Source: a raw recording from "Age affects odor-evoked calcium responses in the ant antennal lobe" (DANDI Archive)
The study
Two-photon calcium imaging of the antennal lobe in living clonal raider ants (Ooceraea biroi, line B; ie1-DsRed, ObirOrco-QF2, 15xQUAS-GCaMP6s). It asks whether odour coding differs between young, nurse-like ants (about two weeks) and older, forager-like ants (about two months). Ants received five general odorants, two alarm pheromones or paraffin oil solvent; odours were at 3% or 48%.

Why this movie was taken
It is one trial of that collection, not chosen for what it shows and possibly uneventful. A 20-day-old worker of the young group gets 48% 4-methyl-3-heptanol, an alarm pheromone, triggered from 2.4 to 7.4 s. GCaMP6s reports calcium in Orco-positive olfactory sensory axons in the glomeruli. Right lobe; up is lateral, right anterior, though the picture may be rotated or mirrored. Top row: mean of 4 planes 25-70 µm deep; bottom: 4 planes 85-130 µm. Left: fluorescence, contrast set per row. Right: dF/F against the first 3 volumes (dark grey none, brighter a rise, black a fall). 40 volumes, 1.21 s apart, 0-47.18 s; 0.385 µm per pixel. Only 8 of 33 planes are used, so some glomeruli are missed. Planes are aligned in x and y only; depth shifts can give flicker or lobe-wide mottling, and bleaching can give slow dimming.

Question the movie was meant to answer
Does fluorescence in the lobe change around the odour, and if so where, when and for how long, as distinct from motion or bleaching?

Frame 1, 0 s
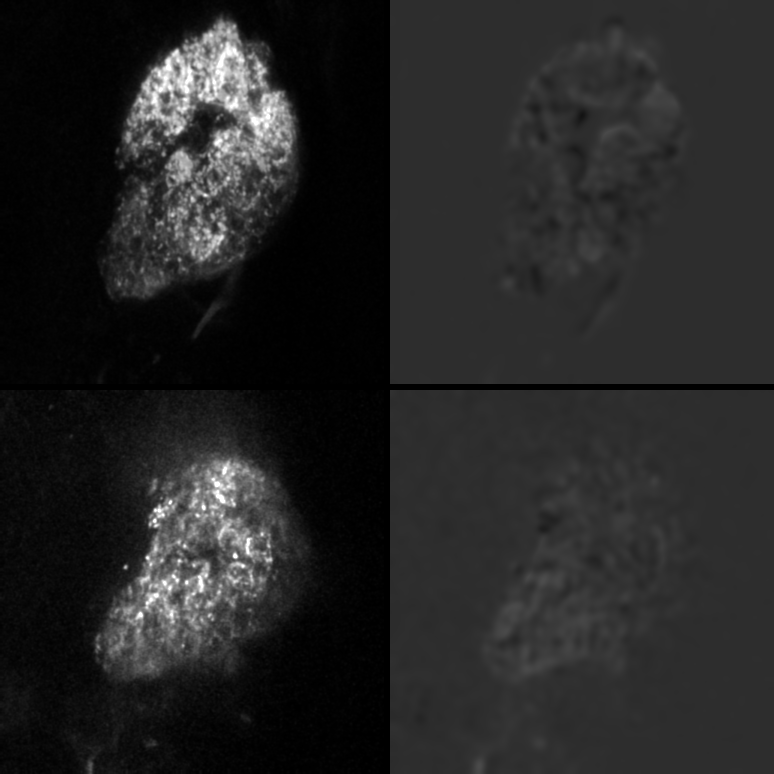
The antennal lobe is the ant's first olfactory relay. Olfactory sensory neurons in the antenna send axons here, and in insects those expressing the same odorant receptor generally converge on one glomerulus, where they excite projection neurons and local interneurons. Clonal raider ants have roughly 500 glomeruli. Orco, the shared co-receptor, drives GCaMP6s, so the signal reports calcium in the sensory axons, the lobe's input rather than its output. Odour-evoked spikes should open presynaptic calcium channels and brighten the matching glomeruli. The test is whether 4-methyl-3-heptanol, an alarm pheromone, recruits a few glomeruli or many in this young worker, and for how long.

The lobe is now at rest, 2.4 s before the odour. Sensory terminals fill both depths with granular resting fluorescence, which reflects axon density and reporter level as well as calcium. The dark gap in the shallower planes lacks labelled axons and is probably a neurite-rich core or a trachea. Relative change is nearly flat, partly by construction because this volume belongs to the baseline. A faintly raised rounded patch at the anterior edge of the shallower planes could be spontaneous firing or a slight depth shift, but cannot be an odour response.

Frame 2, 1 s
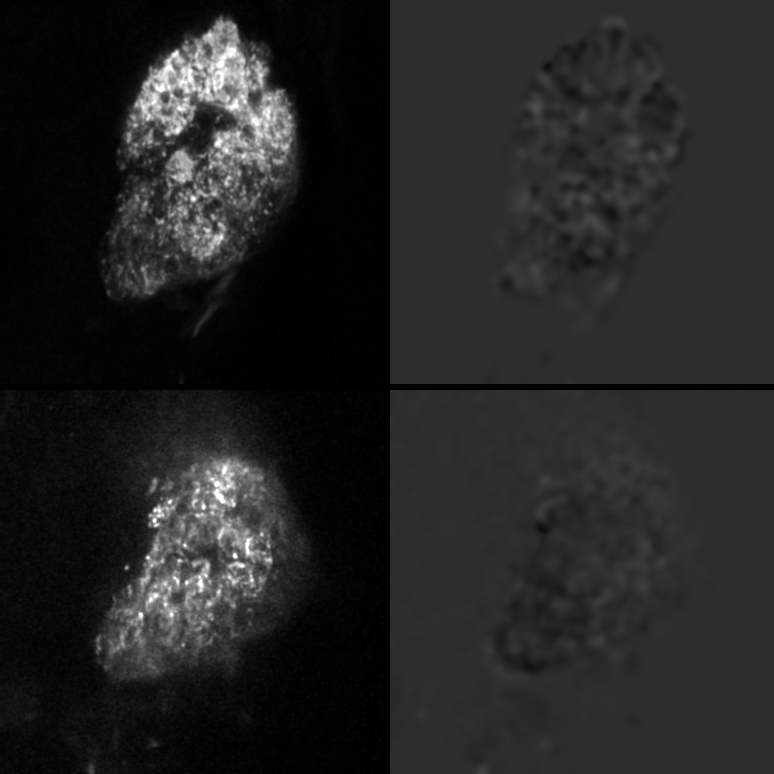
The sensory axons are still at rest, about 1.2 s before the odour, and no glomerulus shows a sustained calcium rise. The rounded anterior patch that was faintly raised in the shallower planes is now slightly below baseline, and the posterior-medial end of the deeper planes has made the same reversal. A glomerulus whose axons had fired a brief spontaneous burst could fade like this. But the sign flips across much of the lobe, and bright and dark borders sit side by side at the posterior edge of the deeper planes. The unlabelled gap has also changed outline slightly. Together these fit the brain moving a little in depth, probably from haemolymph pumping or muscle activity, better than coordinated firing.

This weakens the spontaneous-activity reading of the anterior patch. It also sets the noise level: an alarm-pheromone response should exceed this mottling, fill a glomerulus-shaped territory and persist over several volumes.

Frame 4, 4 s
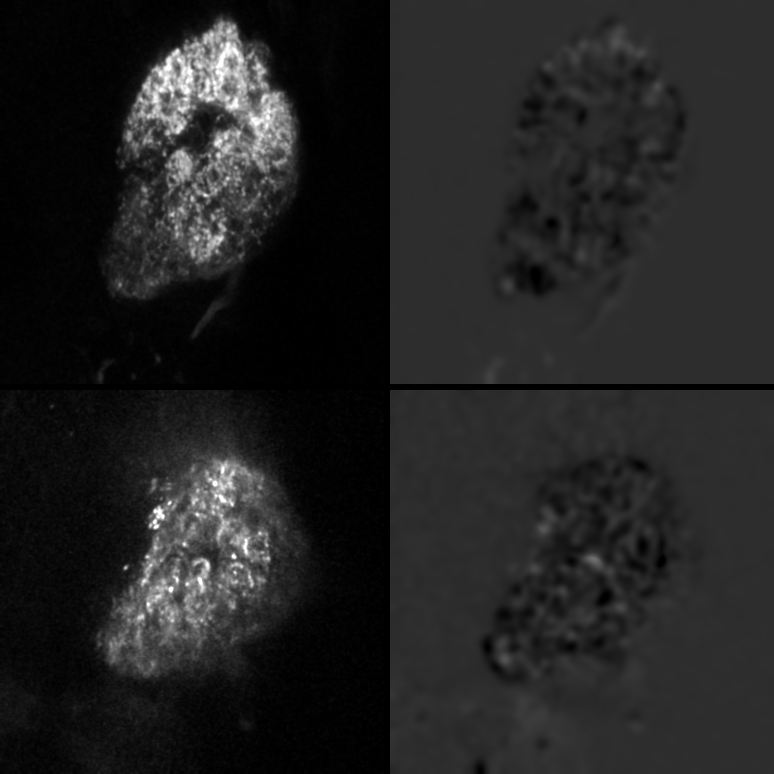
The sensory axons show no clear odour response yet, although the alarm pheromone was triggered about 1.2 s ago. Instead, most of the lobe shows a mix of small falls and weaker rises at both depths. The posterior-medial end of the shallower planes dims most, while a small arc near the middle of the deeper planes brightens.

Reduced firing or presynaptic inhibition could lower axonal calcium, but a depth shift explains this better. Thin labelled processes have come into view medial to the lobe in the shallower planes, and glomerular outlines have changed in the deeper ones, which calcium alone would not do. The change also looks stronger partly because this is the first volume outside the baseline.

The deep arc could be the start of a response, but it is narrower than a filled glomerulus and has appeared in only one volume. Odour travel to the antenna and the slow rise of GCaMP6s could still be delaying the signal.

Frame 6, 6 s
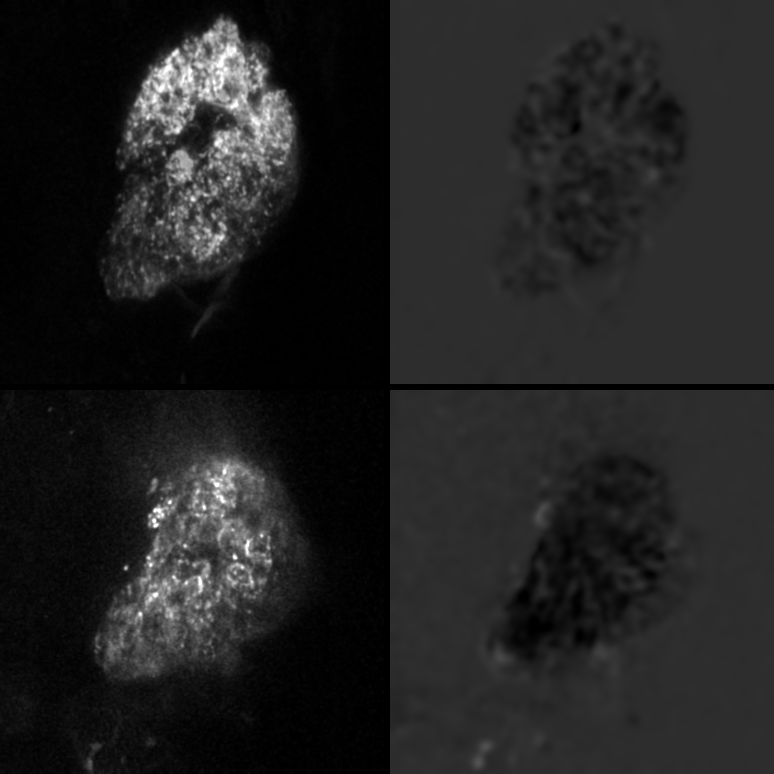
The sensory axons still show no glomerulus-shaped calcium rise, about 3.6 s after the alarm pheromone was triggered. The deep arc has faded over the two volumes since the last note, so it was probably not the start of a response. Instead the deeper lobe falls below baseline almost throughout by 6 s, most strongly toward its posterior-medial end, while the shallower planes fall less and more patchily.

Local interneurons can inhibit sensory terminals in other insects, so broad suppression is possible. However, ring-like glomerular outlines have sharpened in the anterior half of the deep planes while others have blurred, and thin bright rims now border the darkened posterior and medial edges. That points mainly to tissue moving in depth, perhaps because the ant moved, although the odour need not be the cause.

A sparse response could be masked by this drop or lie in planes not shown. Earlier work in this species found that alarm pheromones excite only a few glomeruli.

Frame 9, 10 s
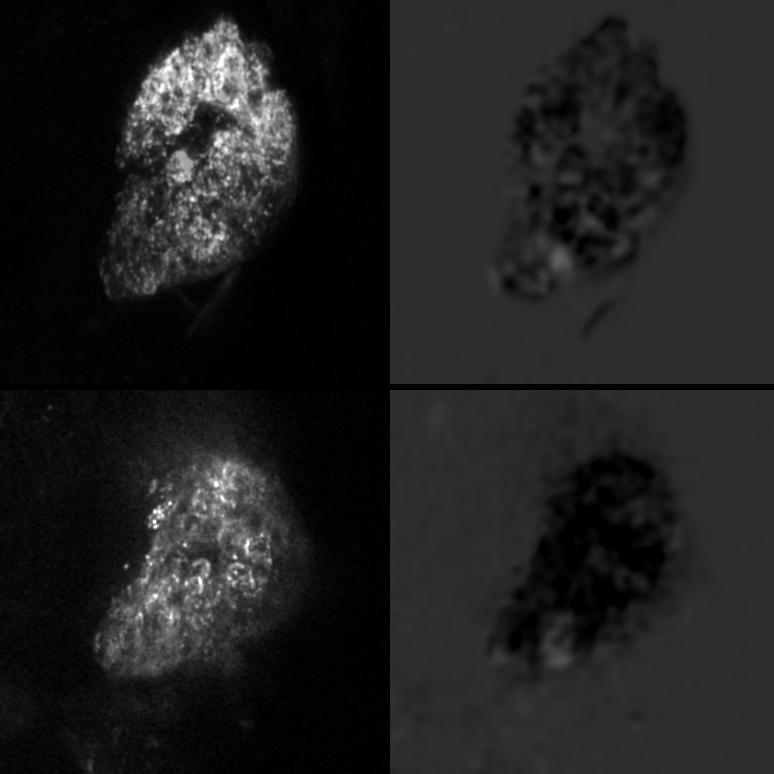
A small territory of sensory axons near the posterior-medial end of the lobe raises its calcium, the first probable response to the alarm pheromone. By 10 s its fluorescence in the shallower planes is about 1.6 times baseline, with a weaker, broader rise at nearly the same position in the deeper planes. Neither was clear at 8 s. Unlike the earlier arc, the patch is broad enough to be a filled glomerulus or a tight cluster, and it rises while its surroundings fall, as expected if axons sharing a receptor fired together.

The brain moves too, because the thin processes medial to the lobe, visible at 7 and 8 s, drop below baseline at 10 s. But the rest of the shallower lobe looks almost exactly as it did at 6 s, when this territory was at baseline, so a new depth does not easily explain the rise. A second trial of this ant with the same odour brightens the same place at the same time, and its ethanol trial does not. The rise comes about 2.3 s after the trigger ended; these axons are probably late to respond, perhaps needing odour to build up. Motion and bleaching probably explain the continuing lobe-wide fall.

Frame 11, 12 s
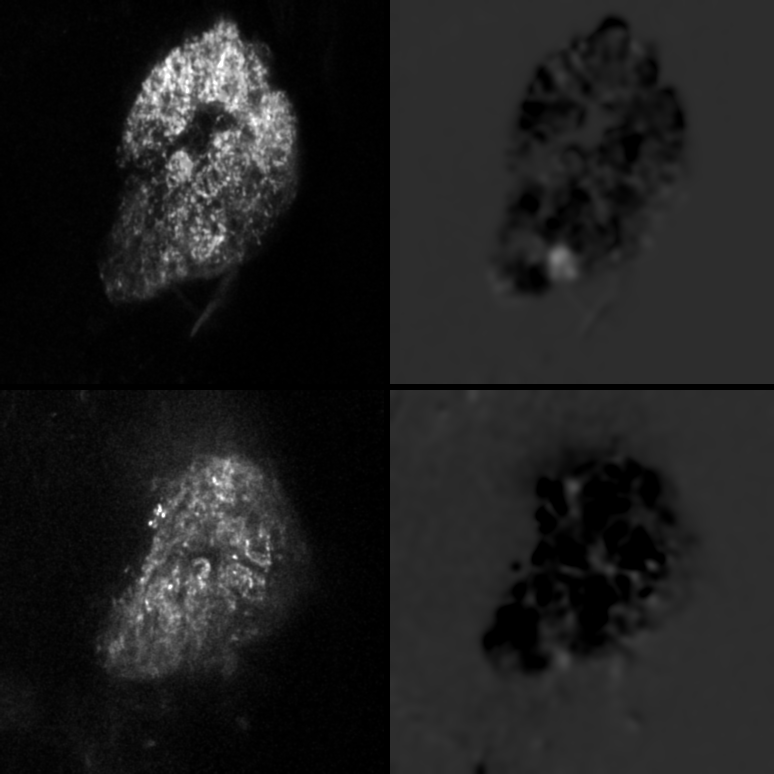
The sensory axons of the posterior-medial territory raise their calcium further, mainly in the shallower planes. The patch brightens and widens at 11 s and by 12 s reaches about 1.9 times baseline as a compact, rounded area roughly 8 µm across, the size expected of one glomerulus or a tight pair. The thin processes medial to the lobe meanwhile return from below baseline to near it, so the patch does not simply follow that movement. Elsewhere the shallower lobe closely resembles volumes from before the rise, when this territory was no brighter than baseline. Axons sharing a receptor and firing together explain this best.

Tissue is still moving in depth: the deeper counterpart shrinks to a small spot by 12 s as glomerular outlines there blur and the fall deepens, and a dark area forms beside the shallow patch. The rise continues 4-5 s after the trigger ended. GCaMP6s decay alone would not make it grow, so odour probably lingers around the antenna or these neurons keep firing. No other territory shows a comparable sustained rise.

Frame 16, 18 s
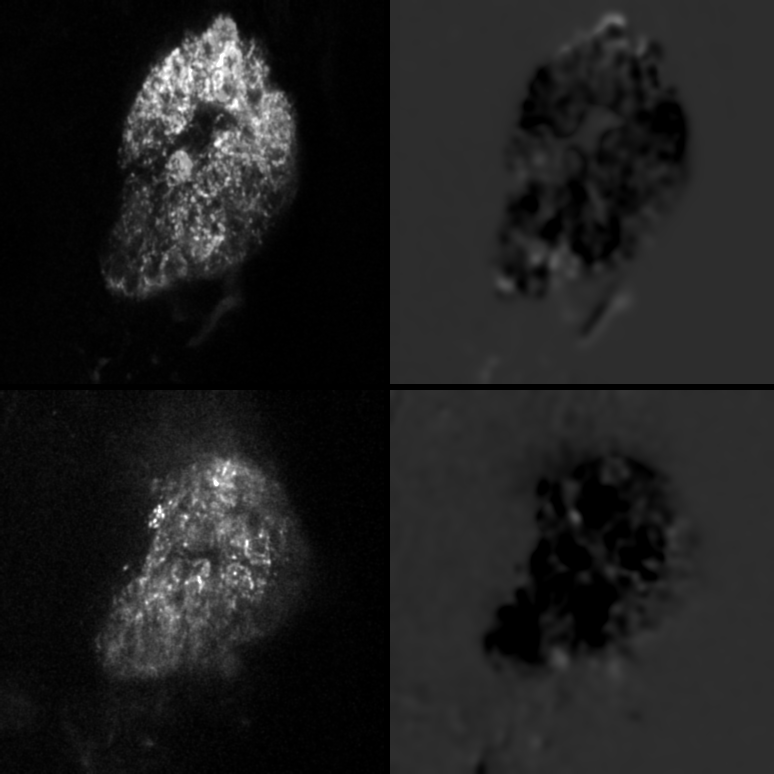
The posterior-medial sensory axons hold their calcium rise, which peaks at about twice baseline at 13-15 s and is still about 1.8 times baseline at 17 s, almost 10 s after the trigger ended. The shallow patch stays compact throughout. This is a late and sustained response for one glomerulus or a tight pair. A lasting rise is not odd here: a similarly placed territory in another young ant given this alarm pheromone stays up for about 20 s, and isopropanol responses in a third ant also take tens of seconds to fade. Lingering odour or slowly adapting neurons could both do this.

At 18 s the rise drops in one step to about 1.4 times baseline, leaving scattered spots and a thin outline. The thin processes medial to the lobe jump sideways in that volume, leaving a dark-bright pair, and a bright rim appears at the lateral tip, so a moved section explains this better than the end of firing. The deeper counterpart also fluctuates, strong at 15 and 17 s and weaker at 16 and 18 s, which is motion laid over a real rise. The shallow lobe-wide fall eases at 13-15 s, then deepens, so bleaching alone cannot explain it.

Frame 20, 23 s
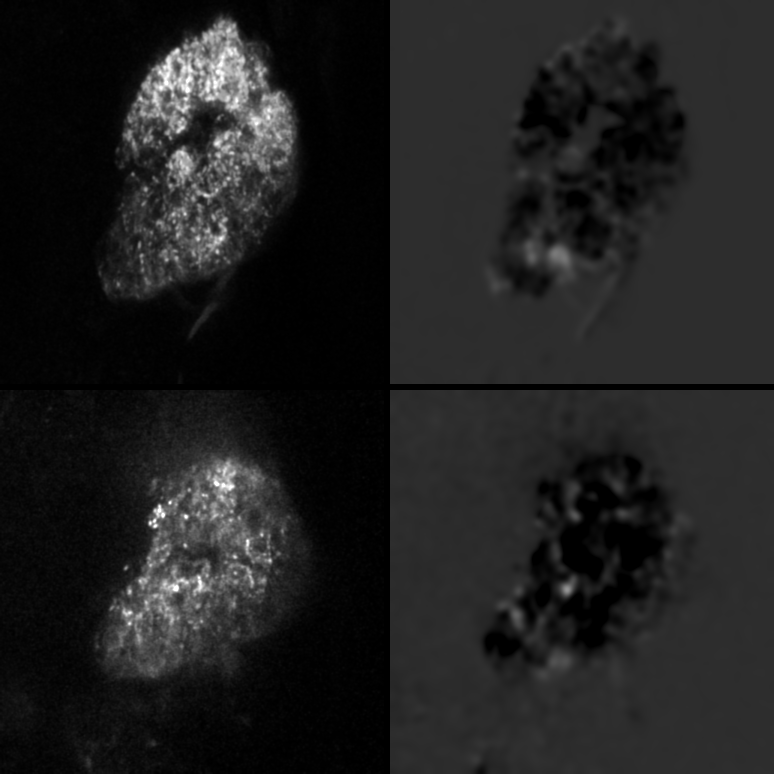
The posterior-medial sensory axons regain their raised calcium, so the loss at 18 s was only a passing change of section. In the shallower planes the patch is back at 19 s at almost 1.9 times baseline, stays near 1.5 through 21 and 22 s, and is about 1.8 at 23 s, when it sharpens into two neighbouring spots, nearly 16 s after the trigger ended. GCaMP6s itself decays within seconds, so the axons are probably still firing, driven by lingering alarm pheromone or by slow adaptation.

The tissue is clearly still moving. A round, glomerulus-sized territory just anterior to the patch falls sharply at 19-21 s, then partly recovers. The deeper fall also eases by 22-23 s as fine terminals in the posterior half come back into focus, so much of that loss is reversible motion, neither bleaching nor lasting inhibition. At 23 s the shallower lobe closely matches a volume from before the odour, when this territory was at baseline, so the section alone does not account for its brightness.

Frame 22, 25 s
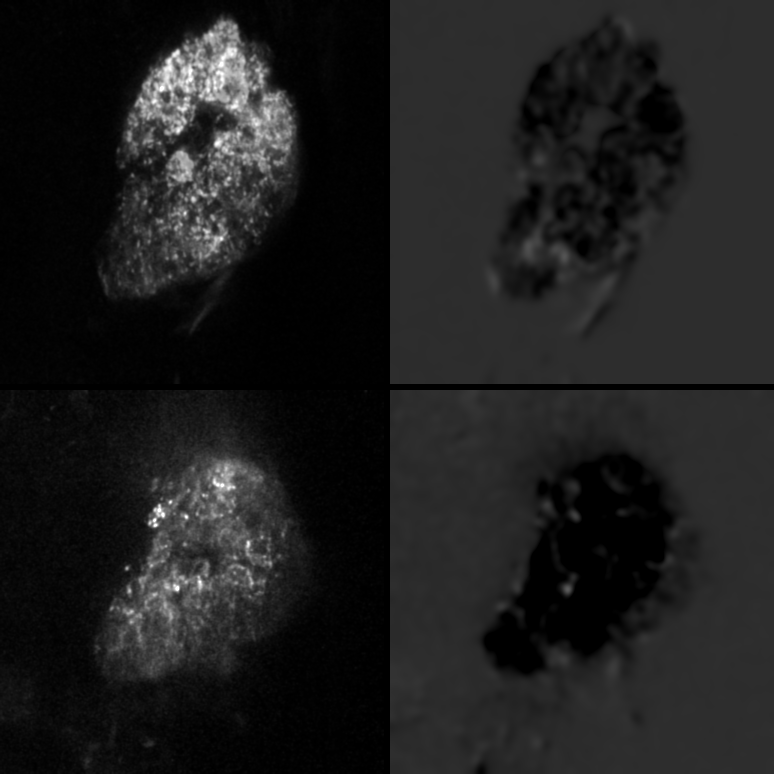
The posterior-medial sensory axons appear to lose most of their calcium rise in one step: the two shallow spots persist at 24 s, at about 1.5 times baseline, then shrink to faint fragments near 1.2 at 25 s. In that same step the thin processes medial to the lobe form a dark-bright pair, so they moved sideways, much as they did when the patch dipped at 18 s. Tissue leaving the sampled section is a likelier cause of so sudden a drop than an abrupt stop in firing, although the response is probably also waning by now.

The deeper lobe drops almost everywhere in the same 1.2 s and its fine terminals blur, while the shallow fall eases over much of the lobe. Bleaching would be slower, and broad inhibition of the axons would probably not affect the depths so differently. A rounded anterior territory in the shallow planes also darkens, probably a glomerulus leaving the sampled depths. No second territory joins the response.

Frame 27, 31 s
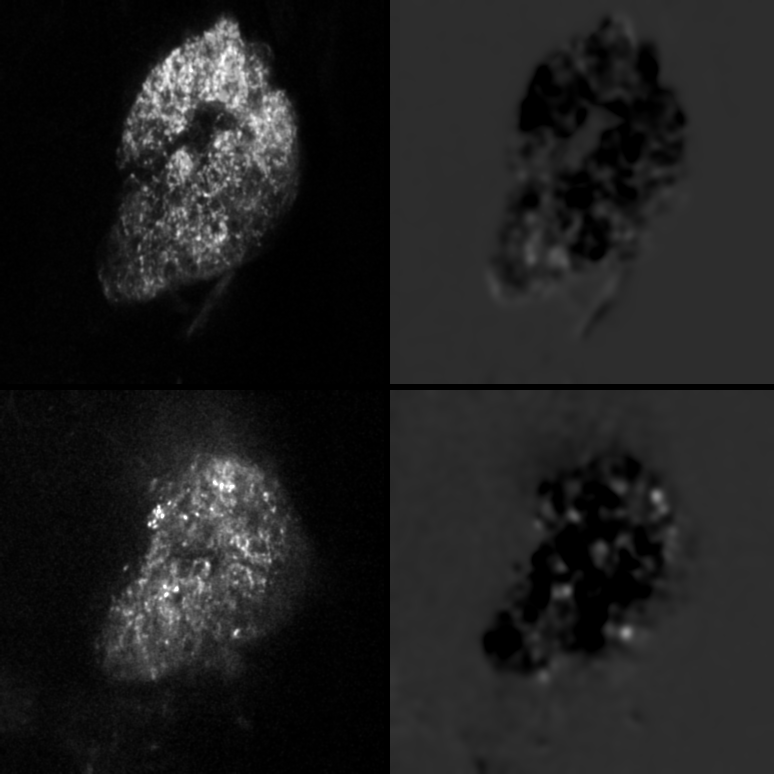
The posterior-medial sensory axons are letting their calcium fall slowly, with dips where the section shifts. Their shallow signal returns to about 1.5 times baseline at 27 and 29 s, drops close to baseline at 28 s, and stands near 1.4 at 31 s as two weaker spots, about 24 s after the trigger ended. The peaks get lower than they were at 13-17 s, which fits one odour response decaying under flickering motion better than repeated bursts.

The deeper lobe partly recovers from its near-uniform fall as different terminals move into the sampled depths. The fall breaks into patches by 27 s, deepens again in places, and is most fragmented at 31 s. Two bright spots then appear together at the anterior-lateral and medial edges, the medial one a sharp new punctum in the fluorescence. Each is narrower than a filled glomerulus, and a compact shallow glomerulus beside the unlabelled gap loses its crisp outline in the same volume, so a depth shift is likelier. Local calcium bursts remain possible, but starting so late they are unlikely to be driven by the odour.

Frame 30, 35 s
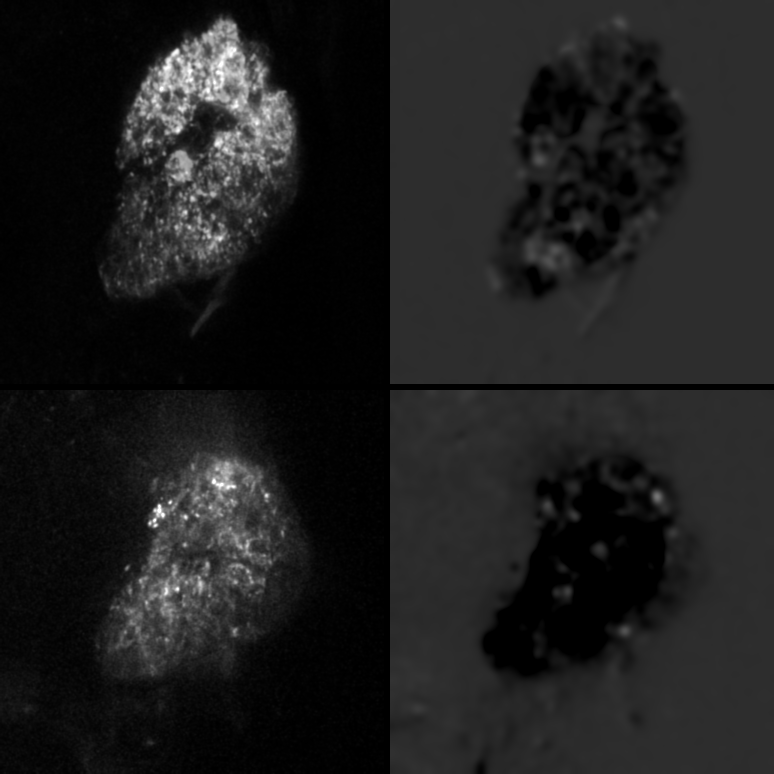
The posterior-medial sensory axons have lost most of their odour-driven calcium. Their shallow signal stays only about 10-25% above baseline from 33 to 35 s, about 28 s after the trigger ended, patchy at first and at 35 s a faint pair of spots with a new dark area beside them. The deeper counterpart has already sunk below baseline with the tissue around it.

The sensory axons in the deeper planes change little until 33 s, dim in places at 34 s, then fall almost throughout at 35 s. Depth movement explains this better than broad presynaptic inhibition. In the same 1.2 s step the shallow fall eases in many places, the compact glomerulus beside the unlabelled gap regains its crisp outline, and the medial processes largely lose their dark-bright pair. Different axon terminals have probably entered the sampled planes.

The two deep edge spots persist through 35 s, dimming gradually. Small bright terminals shifted into view probably explain them better than brief calcium bursts.

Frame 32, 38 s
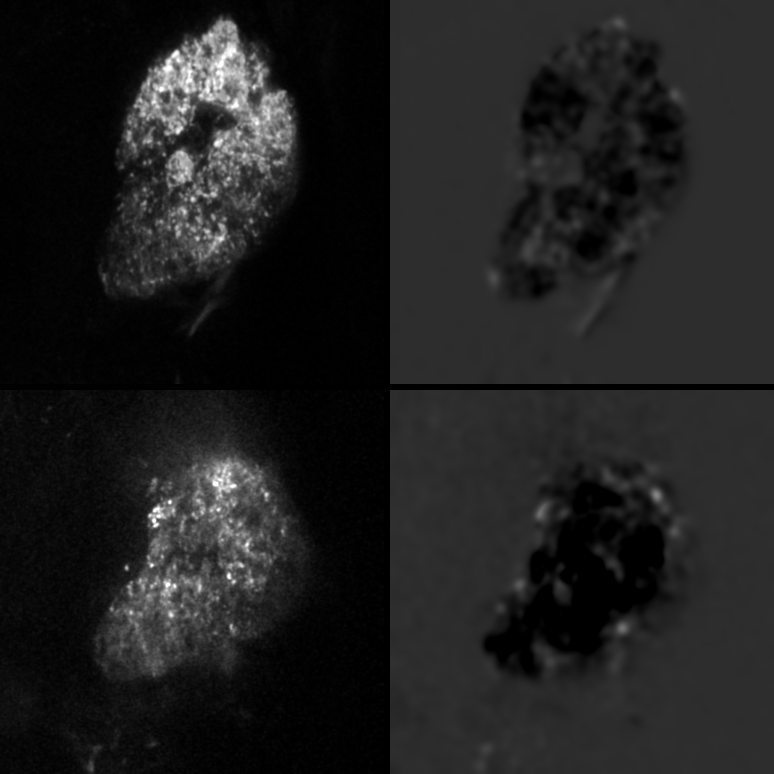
The posterior-medial sensory axons complete their return to rest about 30 s after the trigger ended. Their shallow signal, still about 20% above baseline as weak fragments at 36 s, is at baseline by 38 s. The last step is small, the end of a decline that has run since the 13-15 s peak, so no abrupt loss needs explaining. Lingering odour has probably cleared, or the neurons have adapted.

The deeper fall eases in patches at 36 s, then by 38 s keeps a dark core with brighter spots along its edges, while the shallow fall becomes milder. Recovery this quick argues against bleaching or lasting inhibition as the only cause. A thin structure posterior-medial to the deeper lobe also flips from below to above baseline, as expected of displaced tissue. The medial processes lie nearest baseline at 36 s, so their position does not track the response. The two deep edge spots persist, consistent with bright terminals held in view.

